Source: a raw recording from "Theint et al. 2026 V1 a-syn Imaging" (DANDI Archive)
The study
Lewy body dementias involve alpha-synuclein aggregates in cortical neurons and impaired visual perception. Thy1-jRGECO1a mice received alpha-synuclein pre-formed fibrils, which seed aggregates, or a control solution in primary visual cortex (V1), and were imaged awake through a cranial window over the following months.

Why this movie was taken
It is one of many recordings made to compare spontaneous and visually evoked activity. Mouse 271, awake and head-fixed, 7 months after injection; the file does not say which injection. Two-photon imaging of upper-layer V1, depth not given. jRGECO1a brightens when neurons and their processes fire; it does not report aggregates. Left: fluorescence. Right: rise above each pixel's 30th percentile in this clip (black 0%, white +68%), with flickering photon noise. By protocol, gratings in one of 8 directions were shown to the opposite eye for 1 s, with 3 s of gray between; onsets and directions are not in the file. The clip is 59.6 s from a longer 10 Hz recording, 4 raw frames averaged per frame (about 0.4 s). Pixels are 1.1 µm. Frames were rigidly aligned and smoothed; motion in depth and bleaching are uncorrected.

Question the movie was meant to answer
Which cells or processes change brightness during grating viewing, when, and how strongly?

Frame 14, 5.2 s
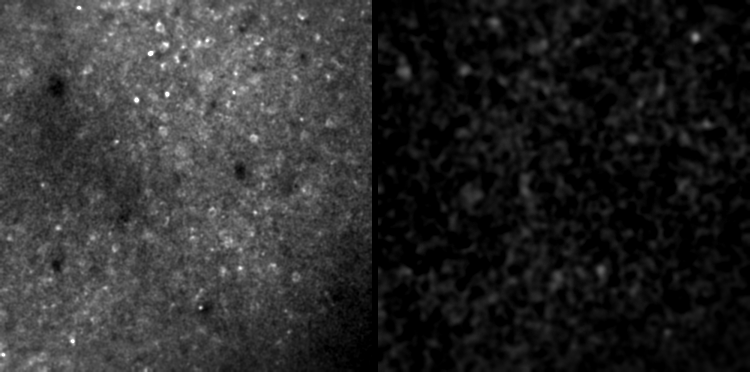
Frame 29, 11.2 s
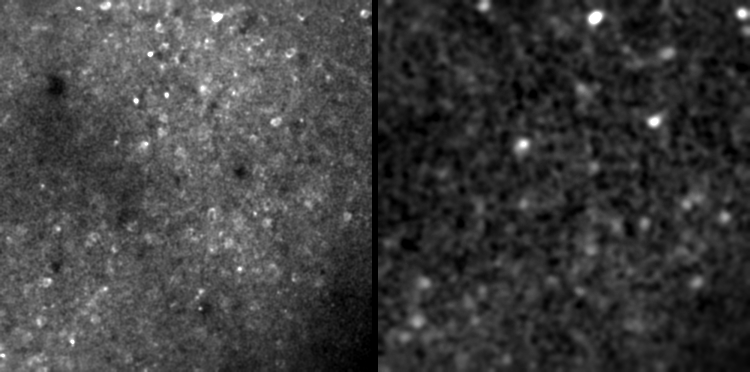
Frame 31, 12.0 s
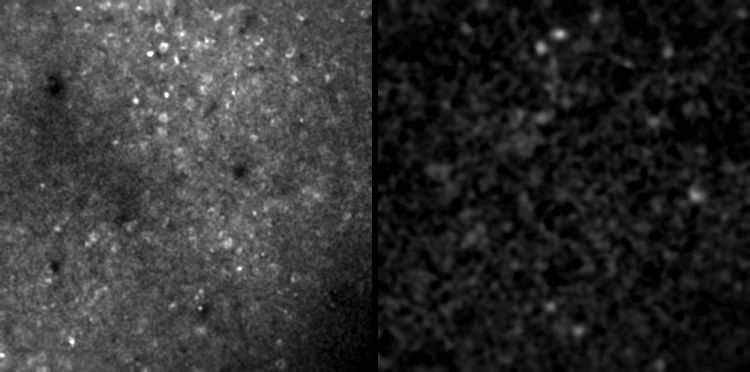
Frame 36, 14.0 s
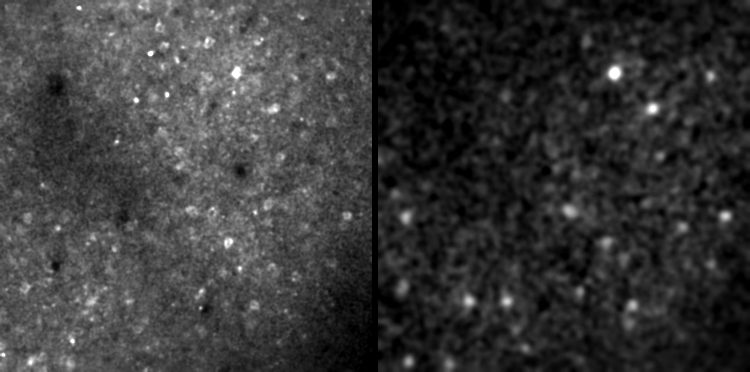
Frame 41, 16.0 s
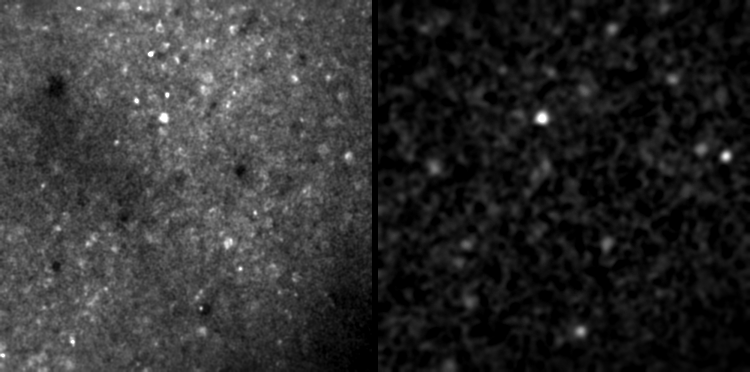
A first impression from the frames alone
Neuropil lows keep stimulus time better than neuropil highs. From the notes, the lows at 5.2, 9.2, 13.6, 17.2, 21.2, 25.6, 41.2-41.6, 45.6, 49.2, 53.6 and 57.2 s all fall at phase 1.2-1.6 s of a 4 s cycle. The named broad highs (4.0, 11.2, 14.0, 15.2, 22.8, 36.0, 40.0, 44.4, 50.8, 56.8 s) scatter across the cycle. Extra lows near 18.8, 48.0 and 50.0-50.4 s break the rule. Several lows come 0.4-0.8 s after the upper-left cell's phase-locked rise. Inference: the most reliable shared effect of the stimulus may be a brief withdrawal of activity, through recruited inhibition or surround suppression, or a trough after the response. Spontaneous or state-related rises would then fill the intervals freely. Without onset times, suppression during the grating cannot be told from a post-grating trough.

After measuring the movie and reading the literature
Visual cortex haze dims after each expected grating
In two awake mice shown striped patterns every four seconds, the diffuse glow of nerve fibres in visual cortex dipped by about 3-6% at the same point of the cycle in 39 of 45 cycles, probably just after the pattern vanished; only in this recording did the dips seem to keep time better than the bright moments.

Between nerve-cell bodies, V1 glows with calcium from dendrites and axons. The first reader proposed that the dim moments of this glow keep stimulus time while the bright ones do not.

What cannot be settled comes first. Onsets were not logged, so offset timing is inferred; the cause and the injection group are untested; and the claim that lows beat highs held in one grating movie of three.

The dip is solid. In the main movie the neuropil has a four-second rhythm (p=0.0015) with a step from +1.7% to -2.8% at one phase, downward in 14 of 15 cycles. Adding each clip's documented start frame gives a clock independent of the pixels. When the dip window is chosen only from the other two grating movies, the dip appears in 13 of 15 cycles in each, 39 of 45 overall, in two mice (p=0.001 each). Three black-screen movies, one from this mouse in the same month, show no significant dip at any phase.

It looks biological. It scales with brightness, unlike screen light, and static puncta keep their contrast, unlike laser or absorption changes. Mouse 122 at 72 um is less clean: puncta change a little and residual motion has a four-second component. Averaging to 0.4 s blurs the edge but cannot make a four-second rhythm.

On the recovered clock, locked cells rise mostly near zero and neuropil bottoms at 1.25-1.55 s. If gratings began at recording start, the dip falls at or just after the end of the one-second grating, favouring a post-response trough over suppression during it. Whether it is an active withdrawal is less clear. It lies below the pre-stimulus second in two movies, not the third (p=0.36); its depth is unrelated to response size; and this indicator decays in 110-180 ms, so loss of drive could suffice.

Lows as better clocks: in main the phase-averaged dip is significant (p=0.016) and the peak is not (p=0.18). The direct difference depends on how many extreme frames are taken, p from 0.002 to 0.18, and weakens in a stricter mask. In the other two movies peaks are significant as well as dips. The highs in main lean towards the period before the drop, so they do not scatter freely.

The source paper could not be read. The nearest opened paper reports visually evoked activation and depression in widefield imaging of Thy1-GCaMP6s visual cortex (PMC11002944). What is left as new is a brief field-wide jRGECO1a neuropil dip seen by two-photon imaging in three movies. It says nothing about synuclein. Aligning full recordings to logged onsets would decide the timing.

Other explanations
1. Suppression during the grating, about 15%. For: main shows almost no rise over the pre-stimulus second (+0.2%). Against: on the inferred clock neuropil is still high or near baseline to 0.85 s and below it by 1.15-1.25 s in 3/3 movies. Logged onsets, the deciding test, are missing.
2. Return to unstimulated level after a response, no active withdrawal, about 15%. For: Thy1-jRGECO1a half-decay is 110-180 ms (PMC6181368), so a one-bin fall needs no suppression; response exceeds later gray clearly in other2 (p=0.002); undershoot below pre-stimulus fails in other3. Against: trough is below both pre-stimulus and later gray in main and other2.
3. Light, laser, absorption or motion in depth, about 5%. Against: scales with brightness; puncta keep contrast in main and other3 (-1.1 +/- 1.0%, 0.9 +/- 1.4%). For: in other2 puncta change 3.5 +/- 1.7% (neuropil 8.4%), and residual motion there has a 0.25 Hz component (power about 6), so part of that movie's dip may be optical. Motion in depth was tested only indirectly, by puncta and structure correlation.
4. Chance: unlikely for the dip; live for lows-versus-highs. Black-screen other4 gives minima R=0.60, p=0.03 and a trough-minus-pre effect of opposite sign, p=0.006, so lone p-values near 0.01 are weak here.

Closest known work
PMC11002944 (Suematsu 2024; passages opened) is nearest. Same: in Thy1-GCaMP6s mouse visual cortex, visual stimulation gives transient activation and depression below pre-stimulus level of similar size, over almost the whole field (5/5 mice). Differs: widefield, uniform-field 10 s stimulation, implanted probe, no timing comparison of dips and peaks.
PMC5519560 (2017; passages opened): two-photon mouse V1 neuropil responds to gratings more reliably than somata and is coherent across the field. Differs: positive responses; no offset dip in the passages read.
PMC6181368 (2018; passages opened): Thy1-jRGECO1a grating responses and decay times; no neuropil dip in the passages read.
PMC8643497 (search abstract only): cortical circuit dysfunction after synuclein seeding.
Left as new: a short, field-wide jRGECO1a neuropil dip at two-photon resolution after 1 s gratings, in 3 movies; and, in one movie only, tighter timing of lows than highs.

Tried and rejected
Additive screen light: rejected. Gain or absorption: rejected for main and other3, not fully for other2. Lateral motion: no strong 4 s line in main. Structure correlation tracks brightness (r=-0.66) but has no 4 s line. Soma onsets are scarce at raw 1.25 s in main (12 against 19-42) but not consistently elsewhere; not used. Steepest falls lock (R=0.69 main, 0.58 other2; n=10) and rises do not (0.21, 0.25), but other3 falls do not (0.07). Response size predicting dip depth: no. Extreme-frame locking in other3: neither lows nor highs. Processing: 0.4 s averaging blurs the edge and cannot place it within a bin; it and rigid alignment have no 4 s period. Measurements used the left panel, not the percentile-based dF/F. The 59.6 s excerpt gives only 15 cycles and about 2 per direction, so direction effects were not tested.

